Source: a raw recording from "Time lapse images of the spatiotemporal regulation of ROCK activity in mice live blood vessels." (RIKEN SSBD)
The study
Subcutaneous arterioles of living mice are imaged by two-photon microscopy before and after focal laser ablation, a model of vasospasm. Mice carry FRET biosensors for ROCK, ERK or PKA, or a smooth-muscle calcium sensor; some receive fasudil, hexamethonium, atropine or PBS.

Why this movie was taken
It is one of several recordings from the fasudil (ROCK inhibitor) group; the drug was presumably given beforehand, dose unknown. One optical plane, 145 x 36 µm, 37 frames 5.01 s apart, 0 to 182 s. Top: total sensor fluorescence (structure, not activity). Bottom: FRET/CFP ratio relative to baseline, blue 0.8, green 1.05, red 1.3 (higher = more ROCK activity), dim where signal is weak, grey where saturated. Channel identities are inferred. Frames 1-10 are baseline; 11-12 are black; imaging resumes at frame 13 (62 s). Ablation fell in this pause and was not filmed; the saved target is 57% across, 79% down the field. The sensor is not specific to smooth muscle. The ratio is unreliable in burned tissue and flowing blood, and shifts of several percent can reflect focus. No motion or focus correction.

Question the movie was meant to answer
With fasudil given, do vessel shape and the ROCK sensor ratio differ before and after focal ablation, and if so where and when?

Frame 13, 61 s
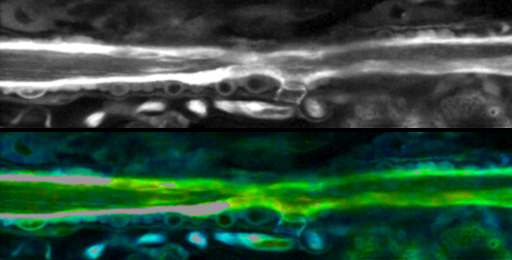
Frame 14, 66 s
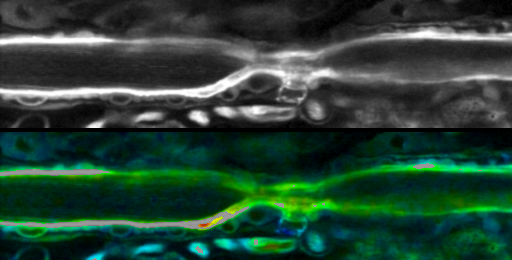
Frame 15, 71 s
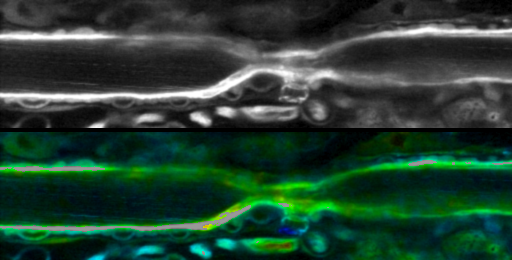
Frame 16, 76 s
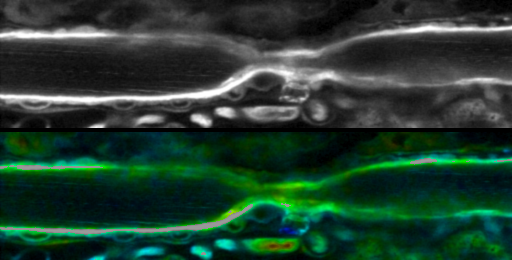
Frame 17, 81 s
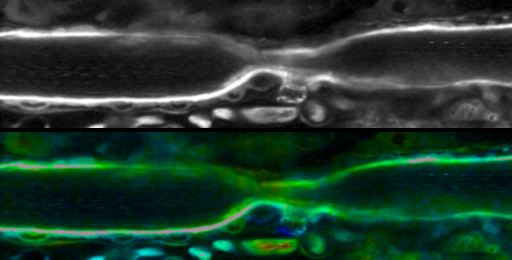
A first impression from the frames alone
The cell under the arch enlarges several-fold in cross-section and then slowly shrinks. Before ablation the ovals here are thin slivers. At 61-71 s one profile under the arch is several times larger in section, while a neighbour has become a smaller round ring. From about 86 s the large profile shrinks to a thin crescent as the throat opens, and its lower outline looks wavy late on. If a circumferential smooth muscle cell keeps its volume, its cross-section should vary inversely with its length, so it would report shortening. An area larger than the diameter change predicts would mean swelling, or a fluid blister under the lining rather than a cell. This could partly separate active shortening from damage without another sensor.

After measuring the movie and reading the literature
Wall cells round up as a wounded vessel clamps
In the first image after a laser wound, all four oval profiles measured in one vessel wall became rounder, and the two nearest the wound were about twice their resting section five seconds later and shrank back over two minutes, which fits ordinary squeezing of the muscle layer but was not shown to follow a fixed cell volume.

What could not be settled comes first. A single plane with no muscle marker cannot prove that the same part of the same cell is followed, and the test for constant cell volume came out mixed.

Beneath the bright lining lie small ovals with a dim core and a labelled rim, probably muscle cells that wrap the vessel, cut across, with the nucleus as the core. Coreless grey profiles between them support this, but it is inferred.

Four were measured. All four became rounder in the first frame after the pause, the frame with the poorest tissue match. Five seconds later three of four were enlarged: 1.5-, 2.1- and 2.3-fold; the fourth was at 0.7. The arch profile peaked at 2.5-fold and fell smoothly to 1.06-fold by 182 s. Its area recovered but it stayed a tilted lens, not a thin crescent, and its notch is probably a border with a coreless neighbour. The neighbouring ring grew; it did not become smaller.

If a cell keeps its volume, area should vary inversely with its length, giving a log slope of -1. My first test gave an average that looked perfect (1.01) but hid a drift from 1.34 to 0.83 and used a diameter that depends on the cell itself. With fixed wall allowances the arch profile gives -0.57 to -0.83, two upstream profiles give about -0.85 to -1.20, and the fourth is too scattered to judge and ends at half its baseline area. The rule is therefore compatible with two of four. The apparent early swelling of the arch cell disappears with the fixed allowance, so neither swelling nor a blister is needed.

Could imaging have made this? In part. One upstream profile read 0.67 and then 1.53 in consecutive frames, and extra ringed profiles appear after ablation in another movie: both suggest plane slip. The resting profiles are only about 1.5 µm tall, so smoothing may exaggerate the fold; a blur control failed and cannot bound it. No averaging or projection was used.

One profile each in two of five other movies rose in area; one fell back fully and one only partly. A third movie shows rounding by eye; the PBS and control movies could not be tested.

The nearest paper opened reports that smooth muscle nuclei deform with contraction. What remains is a live time course in one injured arteriole. I judge it ordinary contraction geometry, with plane slip contributing. It does not separate active shortening from passive narrowing or damage, which was the promise of the finding.

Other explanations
A. Plane slip, a different level of the cell or another cell (as a contributor about 40%, as the sole cause about 15%). For: frame 13 mismatch and 17 px shift; A shrinks to x0.67 at frame 13 then reads x1.53 five seconds later; B ends at x0.48 with the vessel open; new ringed profiles appear after ablation in 13d. Against: D declines smoothly over 24 frames; tissue match 0.83 or more from frame 15. Cannot be excluded without a stack.
B. Swelling next to the burn (about 5%). For: product 1.34/1.25 (core/crest) at frame 14 with one diameter definition. Against: 0.58-0.92 with fixed allowance.
C. Fluid blister under the lining (about 3%). Against: the profile has a labelled rim and was present as a sliver before ablation. The unlabelled space outside its rim is a better place for fluid; untested.
D. Outline, smoothing or brightness artefact (about 10% as a sizeable part). The outline level is set from each frame's own rim and moving the seed changes D by 13 px² at most in the frames listed. But the blur control failed: blurring makes resting outlines leak (D 62 to 347) so it cannot bound the fold; at frame 15 it lowers D (160 to 134 at sigma 1). Blur does not enlarge the big profile, but may hide part of the resting one.

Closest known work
Nearest opened: PMC5371643 (opened at passages), a review stating that spindle-shaped smooth muscle nuclei lie inside the fibre, are subject to contraction and are squeezed into a corkscrew. Same: nucleus shape follows contraction. Different: no live arteriole and no section area followed over time. What is left as new is only the live time course of four profiles in one injured arteriole.
PMC9481242 (opened at passages): two-photon optogenetic constriction of mouse arterioles; the passages returned measure diameter, not cell sections.
PMC7383902 (opened at passages): review of intravital FRET sensors; no arteriole spasm in the passages returned.
PMC11406265 (not opened; abstract opening): laser capillary injury with upstream constriction in brain.
Leads from memory, not opened: classic electron microscopy of constricted arterioles with bulging muscle cells.

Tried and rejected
Centre-based mid-wall diameter: partly circular; replaced by fixed allowances. In a check C's lumen at frames 16 and 18 was a detection error (9 px); tracked lumen is 36 px at frame 16. Blur control failed at baseline. B outlines leak (baseline SD 10; seed spread 52 at frame 17, 46 at frame 21). Watershed leaked or collapsed. 13d frames 13, 15 and 37 and 8b frame 5 outlines failed or are doubtful and were left out. Not done: local diameter in 8b or 13d, any area measurement in the hexamethonium movie, relation to the sensor ratio.

